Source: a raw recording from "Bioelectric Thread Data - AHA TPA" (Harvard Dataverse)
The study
Bioelectric threads are fibrin threads seeded with human iPSC-derived cardiomyocytes (WTC-GCaMP6f), meant to carry excitation between pieces of heart tissue. One isolated, perfused healthy rat heart received three sutures in turn; repeated trials on it are not independent samples.

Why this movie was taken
It is one trial in a proof-of-concept collection on delivering threads by suturing. The left ventricle is mapped with suture 1 in place, with no stimuli on the recorded trigger channel. Four panels show one field: raw grey at left, change at right (black-purple-orange-pale yellow). Top: long-wavelength camera, -dF/F 0-2.5%, bright = depolarised, much affected by motion. Bottom: green camera, dF/F 0-2.5%. Dyes are di-4-ANEPPS and RH237; the green camera also picks up di-4-ANEPPS, so heart-wide brightening there would be voltage; GCaMP6f calcium can come only from the human cells. Camera order is inferred. 512 frames of 8 ms, averaged from 1 ms frames, 0-4.10 s, the whole recording. Change is against a running baseline (0.4 s top, 1.2 s bottom), lightly smoothed, damped in dim areas. Motion is uncorrected; edge flicker can be movement, and glow beside tissue scattered light. Scale and use of a contraction blocker are unknown.

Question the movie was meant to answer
What activity, if any, appears on each camera in the unpaced heart, where and when, and can any signal be attributed to the thread?

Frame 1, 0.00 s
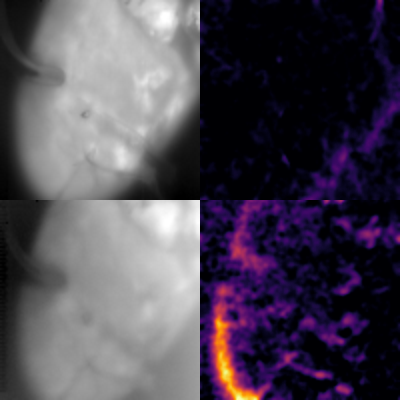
This is an isolated rat heart kept alive by coronary perfusion, with its left ventricle facing the cameras. Normally, sinoatrial pacemaker cells start each beat. Excitation passes through the AV node and Purkinje fibres, then spreads between ventricular myocytes through gap junctions. Sodium current drives the upstroke, and calcium entry and release then trigger contraction. With no stimulus on the recorded trigger channel, any rhythm should be the heart's own.

The suture adds a second population, human iPSC-derived cardiomyocytes in fibrin. Only they carry GCaMP6f, so only they could give a calcium signal, but dye-stained rat muscle can also brighten the green camera. A signal from the thread would therefore have to be confined to it or timed differently from the surrounding muscle. I cannot identify the thread with confidence. A curved strand runs into a notch in the free border and a small dark pit lies in mid-ventricle; neither is seen in recordings of this heart before suturing, so both may belong to the suture, although the strand could also be an instrument touching the wall.

The ventricle shows no organised depolarisation now: the long-wavelength map is nearly dark across the muscle, consistent with electrical rest between beats. The green map is strong mainly along the free ventricular border, with weak mottling inside. That pattern suggests the wall sits in a different position from its running average, probably mechanical movement, rather than an action potential or thread calcium.

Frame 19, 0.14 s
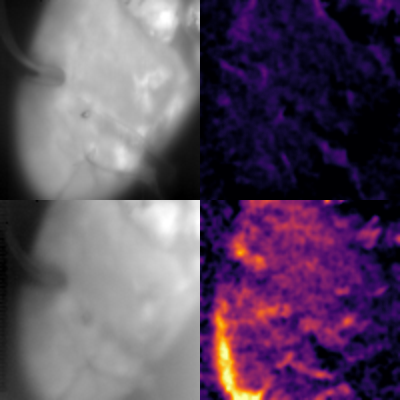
The heart conducts one beat from atrium to ventricle in this interval. Tissue beyond the ventricle's upper right edge, in the position of an atrium, depolarises first: it brightens on the green camera at 0.07-0.09 s, with a faint long-wavelength partner. The ventricular muscle is still at rest through 0.10 s, then depolarises across nearly the whole visible wall by 0.11-0.12 s, brightening on both cameras. The lead of about 37 ms suits AV nodal delay, so this is probably a conducted atrial beat, though it needs to recur before later beats.

The uppermost wall peaks one 8 ms frame after the rest, so activation is fast but not quite simultaneous, as expected from Purkinje delivery plus gap-junction spread. By 0.14 s most of the signal has gone, although the green camera still shows a weaker glow. Half is lost within about 20 ms, which fits the short rat action potential, in which transient outward potassium current drives early repolarisation.

The heart-wide green flash is best read as dye voltage in rat myocytes; GCaMP6f usually decays more slowly. No thread-confined signal stands out. The border glow preceded the beat, so it does not mark this activation.

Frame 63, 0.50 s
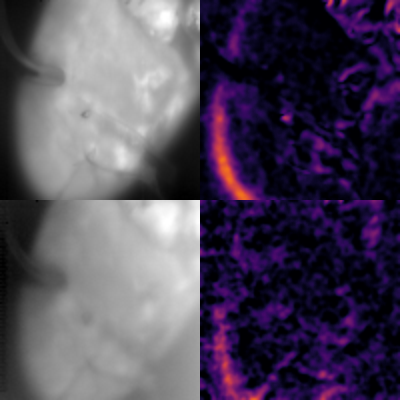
The ventricular myocytes have repolarised and stay at rest, and near the end of the interval the atrium fires again. The ventricular green glow is gone by 0.20 s, and the muscle stays near baseline on both cameras through 0.50 s, with no hidden beat. Loss within about 80 ms of the upstroke fits a short rat action potential and supports dye voltage over slow GCaMP6f calcium.

At 0.47-0.48 s the tissue beyond the upper right edge depolarises on both cameras while the ventricle is still quiet, 0.40 s after its first activation. That repeats the earlier sequence, so the ventricle should follow within about 40 ms if this is a conducted rhythm.

The free border brightens briefly on the long-wavelength camera about 0.13 s after the upstroke, a plausible twitch. From about 0.35 s a slower displacement of the whole heart begins: the free border glows strongly on the long-wavelength camera while fading on the green one, as expected if less bright tissue lies there. It starts too late and runs too slowly for a normal twitch, so the heart probably shifts on its support or with perfusion.

The spot at the mid-ventricular pit appears with this shift and has no clear green partner. It is most likely displaced texture, not thread calcium.

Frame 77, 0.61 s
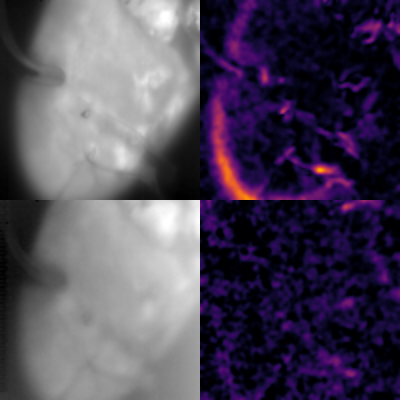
The ventricle fires a second spontaneous action potential, conducted from the atrial one about 40 ms earlier. Its myocytes are at rest at 0.50 s, then depolarise across nearly the whole visible wall by 0.51 s, with both cameras brightening together. That is 0.40 s after the first upstroke, or about 150 beats per minute, which is slow for a rat. The repeated atrial lead supports a conducted beat, probably sinus, and the wide, near-simultaneous activation again fits delivery by the conduction system.

Repolarisation is fast at first: most of the signal is lost by 0.54 s, and a weaker green tail fades by about 0.59 s. A slightly brighter patch beside the mid-ventricular pit stands out at 0.54-0.57 s, but it was faintly present before the beat and fades with the muscle, so it is not convincing thread calcium.

Streaks along textured tissue strengthen on the long-wavelength camera from 0.57 s. A twitch may contribute at this delay, but the slow displacement that began before the beat is still carrying the heart, so the two cannot be separated here.

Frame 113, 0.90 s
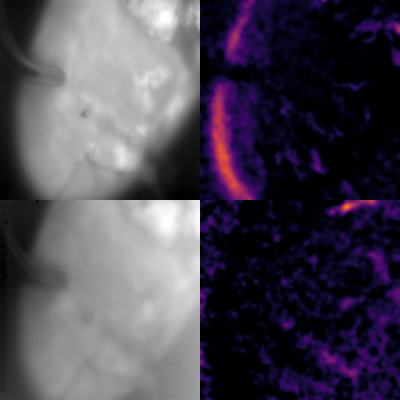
The ventricular myocytes stay electrically at rest between beats while the heart slowly shifts, and the atrium fires at the end of the rest. The ventricle shows no wall-wide brightening on either camera from 0.61 to 0.90 s, so there is no hidden beat. At 0.87-0.88 s the tissue beyond the upper right edge depolarises on both cameras, 0.40 s after its last activation. This third firing makes a regular atrial pacemaker likely, with the ventricle due to follow.

Long-wavelength edge signal leaves the free border, occupies the opposite lower border at 0.67-0.75 s, then returns to the free border from 0.80 s. Beneath this alternation the whole heart completes a larger one-way displacement begun at about 0.35 s. Both are too slow and too late to be mainly this beat's twitch; swinging or perfusion is the likelier driver.

A small green spot below the mid-ventricular pit strengthens from about 0.6 s and persists to 0.90 s. Its brightness rises in step with the displacement of the heart, and similar patches appear at other textured sites, so it is displaced texture rather than thread calcium.

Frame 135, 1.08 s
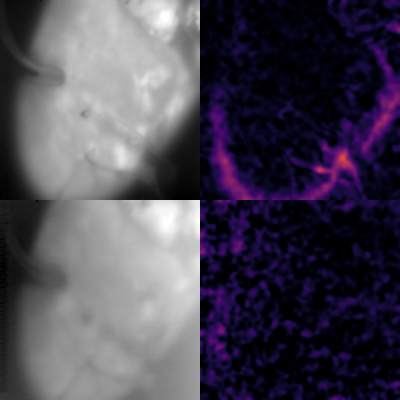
The ventricle fires a third spontaneous action potential, 35-40 ms after the atrium and 0.40 s after the second upstroke. Its myocytes are at rest at 0.90 s and strongly depolarised by 0.91 s on both cameras. The upstroke is briefly uneven: the middle and lower wall are already near peak while the uppermost wall and the free border above the notch are only about half risen, then catch up within one 8 ms frame. Those areas therefore activate slightly late. By 0.93 s the signal is already in early repolarisation; green is weak by 0.95 s and gone by 0.99 s, again favouring dye voltage. It is reduced over bright, textured patches, perhaps epicardial fat or vessels that add fluorescence without firing.

Free-border edge signal peaks again at about 1.01 s, roughly 0.1 s after the upstroke, a timing that suits a twitch. Opposite-border signal rises too while the slow displacement of the heart begins to reverse.

The green spot below the mid-ventricular pit was present before the beat and fades gradually to about 1.1 s as the heart moves back. No beat-triggered calcium rise is evident, and nothing is attributable to the thread.

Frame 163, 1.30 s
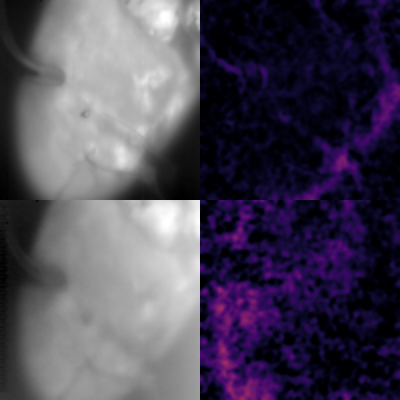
The atrium fires again, and the ventricular myocytes begin a fourth spontaneous action potential at the end of this interval. The tissue beyond the upper right edge depolarises at 1.26-1.27 s on both cameras while the ventricle is still at rest. At 1.30 s, just under 40 ms later and about 0.4 s after the third upstroke, a weak, patchy glow spreads across much of the wall on the green camera, with a faint haze on the long-wavelength camera. The ventricle was quiet one frame earlier, so this is the start of depolarisation, not a missed peak.

The glow is in a diagonal band from the far upper wall to the free border below the notch and again lower down; the free border above the notch has not yet risen. Part of the free-border strength is older edge signal from movement.

The mechanical cycle does not repeat exactly. Long-wavelength free-border signal is present at 1.08 s and gone by 1.23 s, while the opposite border returns by 1.30 s. Perfusion or swinging probably contributes alongside the twitch.

A faint long-wavelength spot at the mid-ventricular pit at 1.19-1.26 s lacks a distinct green partner, so it offers no evidence of thread calcium.

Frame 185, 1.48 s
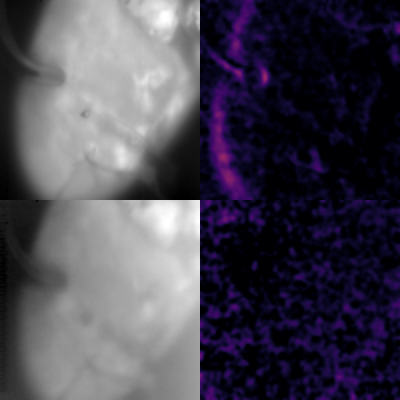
The ventricular myocytes complete the fourth spontaneous action potential. Nearly the whole visible wall is saturated on the green camera by 1.31 s, the next frame after the patchy glow at 1.30 s, confirming that the glow was early depolarisation. The uppermost wall and the free border above the notch, which lagged at the start, stay relatively bright as the rest falls, as expected for tissue that activates a few milliseconds late. Green weakens by 1.33-1.36 s and is near baseline at 1.39 s. The long-wavelength response peaks with it at 1.31 s and is only a faint haze by 1.33 s, since it too has begun to recover. This upstroke again comes about 0.4 s after the last.

From 1.39 s long-wavelength edge signal leaves the opposite border and grows along the free border, peaking near 1.43 s. That is about 0.12 s after the upstroke, close to the delay of the free-border peaks after the first and third beats. A twitch therefore probably drives this part of the motion, although the opposite-border signal keeps no such fixed delay.

The bright arcs where the curved strand meets the border notch lack a matching rise on the green camera, so they look like movement, not thread calcium.

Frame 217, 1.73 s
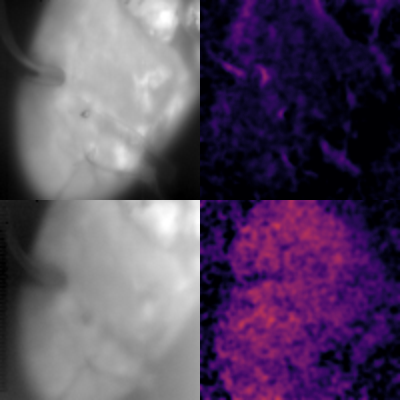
The atrium and then the ventricle fire a fifth spontaneous beat after a full electrical rest. From 1.48 to 1.69 s the ventricular muscle shows no wall-wide signal. At 1.66-1.68 s the tissue beyond the upper right edge depolarises on both cameras, appearing first at its far edge and reaching the upper part one frame later. The ventricle follows at 1.70 s, about 36 ms behind. Its uppermost wall and the free border above the notch again lag before the whole wall saturates at 1.71 s. The green glow at 1.73 s, with only a long-wavelength haze, is therefore recovery, not the rise. The spacing is again about 0.4 s, which supports one regular atrial pacemaker driving the ventricle.

While the muscle is electrically quiet, edge signal passes from the free border to the opposite border by 1.60-1.64 s, so the wall is shifting. The arcs at the curved strand flicker on and off from frame to frame within this rest, strongest near 1.56 s, suggesting that the strand vibrates independently. On the green camera its notch looks darker than muscle during the beat, but the map is damped in dim areas; in proportion to its own brightness it rises and falls like the muscle, so no separate thread calcium is evident.

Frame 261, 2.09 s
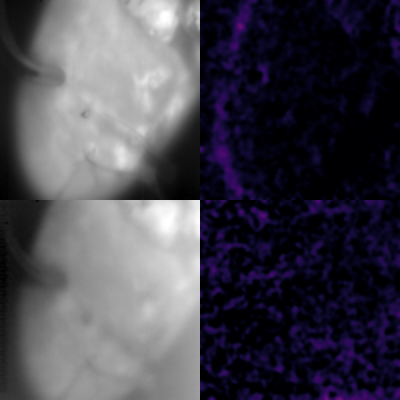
The ventricular myocytes repolarise after the fifth beat and stay at rest, and the atrium starts the sixth beat before the interval ends. The wall-wide green signal seen at 1.73 s is gone by about 1.79 s, which again suits a short rat action potential reported by dye. At 2.06-2.07 s the tissue beyond the upper right edge depolarises, on schedule 0.40 s after its last firing. The ventricle has not yet followed by 2.09 s, as expected with an AV delay of just under 40 ms.

The wall keeps moving during this rest. Long-wavelength free-border signal peaks at about 1.81 s, roughly 0.11 s after the upstroke, as after the fourth beat, so a twitch probably contributes. The signal then passes to the opposite border by 1.91-1.97 s, nearly vanishes at 2.03 s and faintly returns to the free border by 2.09 s; that later movement keeps no fixed delay after the beats.

The curved strand vibrates most clearly at 1.82-1.92 s, after repolarisation. Green spots at its tip at 1.84 and 1.87 s each last one 8 ms frame and alternate with the long-wavelength arcs. A calcium rise would not switch on and off this fast, so strand movement is the better reading.

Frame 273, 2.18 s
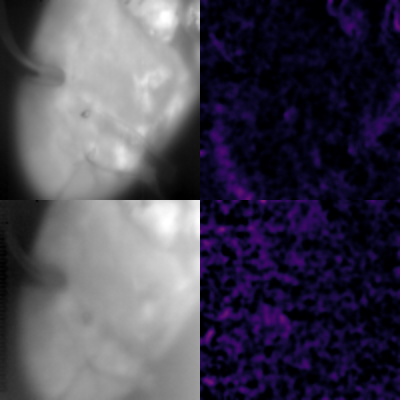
The ventricular myocytes fire a sixth spontaneous action potential, following the atrial activation at 2.06 s by about 39 ms and caught here from rest through recovery. They are almost quiet at 2.09 s and strongly depolarised across nearly the whole visible wall by 2.10 s, so the upstroke crosses the wall within one or two 8 ms frames. The uppermost wall recovers a little later than the rest, suggesting that it was excited last. Six beats in about 2 s give a mean cycle near 0.4 s, consistent with a steady atrial pacemaker conducting to the ventricle.

Recovery is fast, then slow: the green signal halves by about 2.12 s, then tails off to near baseline by 2.17 s. This shape suits a rat action potential, in which transient outward potassium current brings a rapid early fall. The long-wavelength signal is weaker and has mostly gone by 2.13 s, when streaks along textured tissue suggest early contraction disturbing it.

The green tail is wall-wide, and the curved strand's notch follows the same time course as muscle; it looks weaker at the peak because the map is damped in dim areas. The arcs there at 2.17 s and the faint patch by the pit at 2.18 s do not establish thread calcium.

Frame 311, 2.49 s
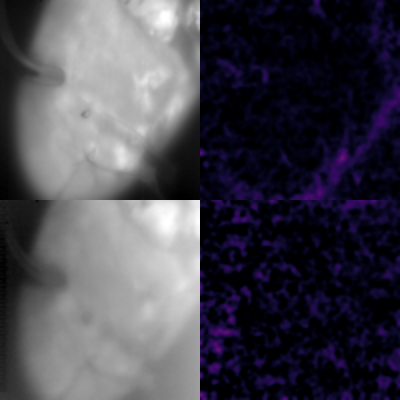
The ventricular myocytes are in electrical diastole after the sixth beat, and the atrium fires the seventh beat just before the interval ends. The residual green tail at 2.18 s has faded by 2.23 s, and neither camera shows wall-wide depolarisation through 2.49 s, so there is no extra beat. From 2.45 s a patch appears at the far right edge, and by 2.46-2.47 s the tissue beyond the upper right edge is depolarised on both cameras. This 8 ms progression shows excitation sweeping through the visible atrial tissue toward the upper part of the field. The ventricle is due about 40 ms after it.

The wall still shifts during this rest. Long-wavelength signal at the free border has a small peak near 2.20 s, about 0.1 s after the upstroke, as expected for a twitch. It then nearly disappears by 2.33-2.38 s and grows along the opposite border at 2.41-2.47 s. That border lit up about 0.33 s after the upstroke, against about 0.2 s after the fifth, so this component does not track excitation; swinging or perfusion could drive it.

The strand's arcs blink on at 2.23 and 2.33 s, fitting vibration. The small green patch near the strand at 2.38 s does not persist, so it does not support thread calcium.

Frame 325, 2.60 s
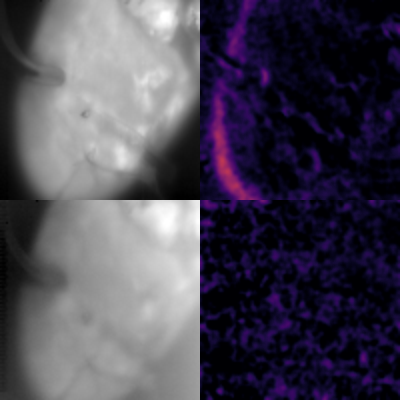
The ventricular myocytes fire a seventh spontaneous action potential, about 38 ms after the atrium and 0.4 s after the sixth, so the heart's own pacemaker is holding its rhythm. They are at rest at 2.49 s. In the first frame of the upstroke, at 2.50 s, the diagonal band across the wall and the lower wall are nearly half depolarised while the uppermost wall is still at rest; one 8 ms frame later nearly all of it is saturated on the green camera, with a weaker long-wavelength signal. Recovery again has two phases: the green signal drops steeply by 2.53 s, then fades to near baseline by 2.58 s. This fits early outward potassium current followed by slower late repolarisation, although contraction may distort the tail.

The bright textured patches respond less than open muscle at the peak, probably because they add fluorescence that does not change with voltage.

From 2.54 s the wall shifts, with long-wavelength signal growing along the free border, as after the fourth and fifth beats, so a twitch probably contributes. The strand's arc at 2.60 s has no distinct green partner, and no lasting local glow marks thread calcium.

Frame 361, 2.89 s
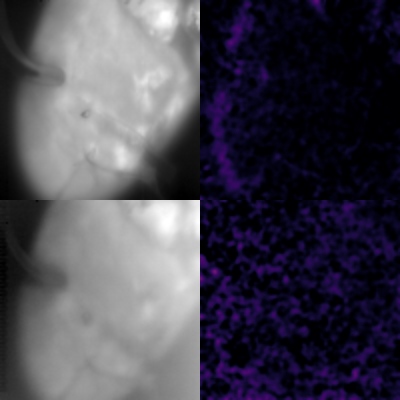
The ventricular myocytes rest electrically after the seventh beat, and the atrium fires the next beat as the rest ends. No wall-wide ventricular depolarisation appears on either camera from 2.60 to 2.89 s. At 2.85-2.87 s the tissue beyond the upper right edge depolarises on the green camera, with a weak long-wavelength partner, 0.40 s after its last firing. Its far right edge leads again, so the visible atrial tissue is excited along the same route each time. The eighth ventricular beat is now due.

The heart still shifts as a whole. Long-wavelength edge signal is strong along the free border until 2.65 s, crosses to the opposite lower border by 2.70 s, persists there to 2.79 s, then fades as a faint free-border signal returns. The free-border peak, about 0.13 s after the upstroke, fits a twitch. The opposite border, by contrast, has lit up roughly every 0.3 s across the recording, faster than the 0.4 s beat, so swinging or pulsatile perfusion is a likely driver of that part.

The star-shaped signal where tissue strands meet the lower border rises and falls with that edge. It lacks a green counterpart, so it fits displacement rather than thread calcium.

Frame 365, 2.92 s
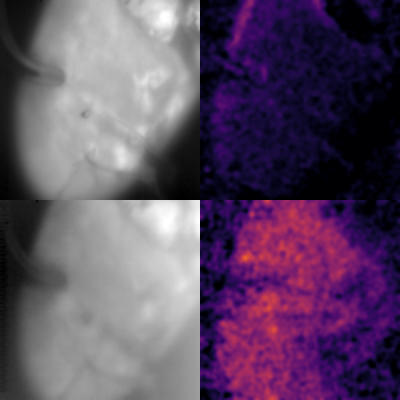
The ventricular myocytes fire an eighth spontaneous action potential, 0.40 s after the seventh and about 38 ms after the atrium, so the intrinsic rhythm stays regular. They are at rest at 2.89 s, and by the next sample nearly the whole visible wall is depolarised on both cameras. The uppermost wall peaks one 8 ms frame after the rest, so the wall is crossed very fast but not all at once.

Early repolarisation begins at once. The green signal, saturated over much of the muscle, drops clearly by the second 2.90 s sample and is well down by 2.92 s, as expected when transient outward potassium current follows the rat upstroke. The long-wavelength signal peaks in the same sample and decays alongside it. Fluorescence rising on one camera while falling on the other supports a voltage-driven dye shift over GCaMP6f. The long-wavelength response is only about a fifth of the green one, so that camera's beats look faint as soon as recovery starts.

The textured patches again respond weakly. Small green spots near the pit at 2.92 s fade with the muscle, giving no evidence of thread calcium.

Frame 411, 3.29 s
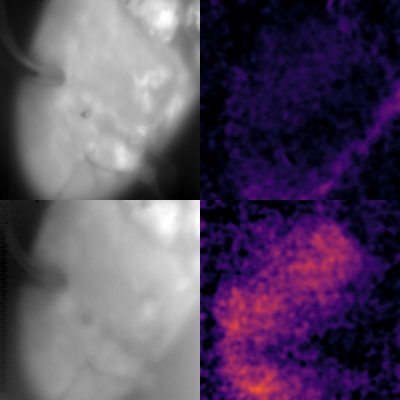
The ventricular myocytes rest after the eighth beat, the atrium fires, and a ninth ventricular action potential begins about 0.4 s after the last upstroke. The ventricular green signal is gone by 2.98 s and stays at baseline to 3.27 s. At 3.25-3.26 s the tissue beyond the upper right edge depolarises on both cameras, far right edge first, and the ventricle follows about 39 ms later. At 3.29 s its depolarisation is uneven: a diagonal band joins the far upper wall to the free border below the notch, with another strong area lower down, while the uppermost wall and the free border above the notch have barely begun. The ventricle was quiet one frame earlier, so this is a wavefront caught mid-upstroke, as in the third, fifth and seventh beats. Separated early areas fit Purkinje delivery at several sites.

The opposite border brightens at 3.04 s and again at 3.27-3.29 s. The second time coincides with the upstroke, too early for a twitch from this beat, which supports swinging or perfusion.

No local green rise appears in the ventricle during rest, and the new activity spans muscle, so nothing is attributable to the thread.

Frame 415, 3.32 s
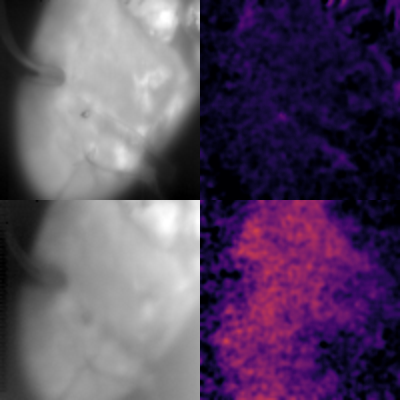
The ventricular myocytes complete the ninth action potential, confirming that the uneven pattern at 3.29 s was a wavefront caught mid-upstroke. By 3.30 s nearly the whole visible muscle is strongly depolarised on the green camera, including the uppermost wall and the free border above the notch that had lagged. The uppermost wall then stays among the brighter areas as the signal falls, so later activation probably left it later in recovery, though a larger local signal would look similar.

Recovery starts at once: the green signal drops steeply by the first 3.31 s sample, then more slowly to a wall-wide residue at 3.32 s. The long-wavelength response peaks at 3.30 s with the same weak textured patches, and is mostly gone by 3.31 s.

At 3.32 s the opposite-border signal fades and faint streaks appear along textured tissue, perhaps the first contraction. A tiny long-wavelength spot at the pit has no distinct green partner, so thread calcium remains undemonstrated.

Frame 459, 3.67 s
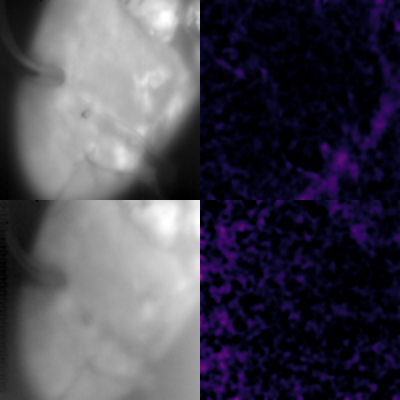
The ventricular myocytes return to electrical rest after the ninth beat, and the atrium fires the tenth. The wall-wide green residue at 3.32 s is gone by 3.38 s, and no new depolarisation spreads across the ventricle through 3.67 s. At 3.65-3.66 s the tissue beyond the upper right edge depolarises strongly on the green camera, with a long-wavelength partner; only a weak remnant is left at 3.67 s. It comes 0.40 s after the previous atrial activation, starts at the far right edge and lasts about 20 ms, as before every earlier beat. The ventricle is therefore due at about 3.69 s.

The heart meanwhile shifts. Long-wavelength signal peaks along the free border at about 3.41 s, roughly 0.12 s after the upstroke, fitting a twitch. It then occupies the opposite border from 3.55 s while faint green gathers along the free border. Because the long-wavelength map is inverted, this pairing fits the heart translating toward the free border. Its recurrence about 0.3 s after 3.29 s again suggests swinging or perfusion. The long-wavelength pit spot comes and goes with the free-border signal and has no green partner, so it is probably displacement, not thread calcium.

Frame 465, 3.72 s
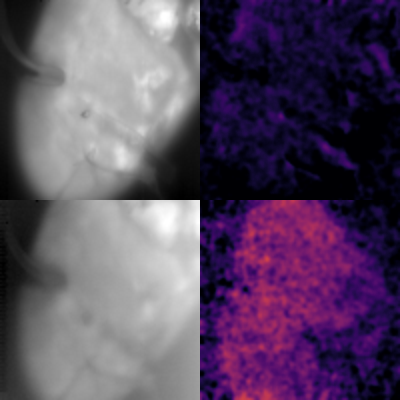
The ventricular myocytes fire a tenth spontaneous action potential, on schedule about 0.4 s after the ninth and 37 ms after the atrium. They are at rest at 3.68 s. At 3.69 s depolarisation is again uneven: the strongest green signal runs diagonally from the far upper wall to the free border below the notch and continues lower down, while the uppermost wall and the free border above the notch lag. This resembles the ninth upstroke, so the heart probably uses the same activation route each time, as expected if Purkinje fibres deliver excitation to fixed sites.

By 3.70 s the open muscle is saturated, and the lagging areas have caught up. They remain relatively bright as the signal falls steeply, then more slowly, to 3.72 s, consistent with later activation. The long-wavelength signal follows the same course, with streaks along textured tissue at the end, perhaps early contraction.

The patch beyond the upper edge at 3.67 s is gone before the ventricle fires. Atrial tissue recovers quickly, so its short life fits the tail of the atrial action potential that led this beat. No separate thread signal appears.

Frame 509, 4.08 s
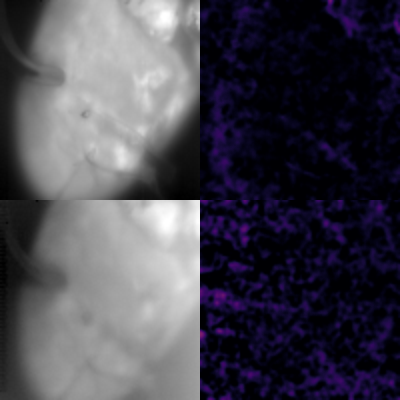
The ventricular myocytes return to electrical rest after the tenth beat, and the atrium fires once more just before the interval ends. The wall-wide green signal at 3.72 s is gone by 3.78 s, and the ventricle stays quiet through 4.08 s. At 4.04-4.06 s the tissue beyond the upper right edge depolarises on both cameras, far right edge first, so the eleventh ventricular beat is due at about 4.09 s. Ten ventricular upstrokes from 0.11 to 3.69 s give a mean cycle of 0.40 s, or about 150 beats per minute, each led by the atrium, consistent with one steady atrial or sinus pacemaker.

The heart shifts during this rest: long-wavelength signal peaks at the free border about 0.1 s after the upstroke, as expected for a twitch, leaves after 3.84 s, fills the opposite border at 3.96-4.02 s and nearly vanishes by 4.08 s. Weak green mottling near the free border suggests the same translation.

A tiny green spot near the strand's end at 3.84 s lasts a single 8 ms frame, too brief for typical GCaMP6f decay; it is probably strand movement or noise. The recording thus shows rat voltage plus motion; thread activity remains undemonstrated, though a small calcium signal could be hidden.

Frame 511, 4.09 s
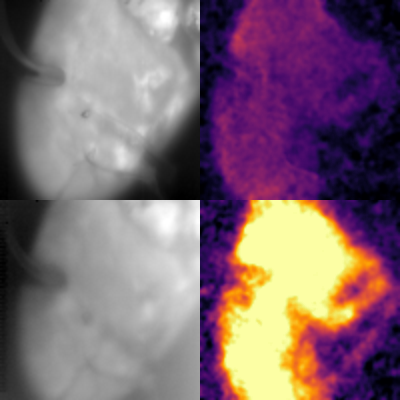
The ventricular myocytes fire an eleventh spontaneous action potential, on schedule about 0.4 s after the tenth and 39 ms after the atrial activation at 4.05 s. Eleven upstrokes keep the mean rate near 150 beats per minute, and each follows the atrium by 34-40 ms, so one atrial, probably sinus, pacemaker drives the heart throughout.

The upstroke follows the same route as in the ninth and tenth beats. Green signal first appears in a diagonal band from the far upper wall to the free border below the notch, and separately lower down, while the uppermost wall and the free border above the notch lag. About 8 ms later those areas are as saturated as the rest, so they activate late rather than respond weakly. The repeated pattern favours Purkinje delivery to fixed sites, though no focal origin is resolved.

The long-wavelength camera brightens alongside, supporting dye voltage. The textured patches again respond less. The recording ends before recovery, with nothing attributable to the thread.

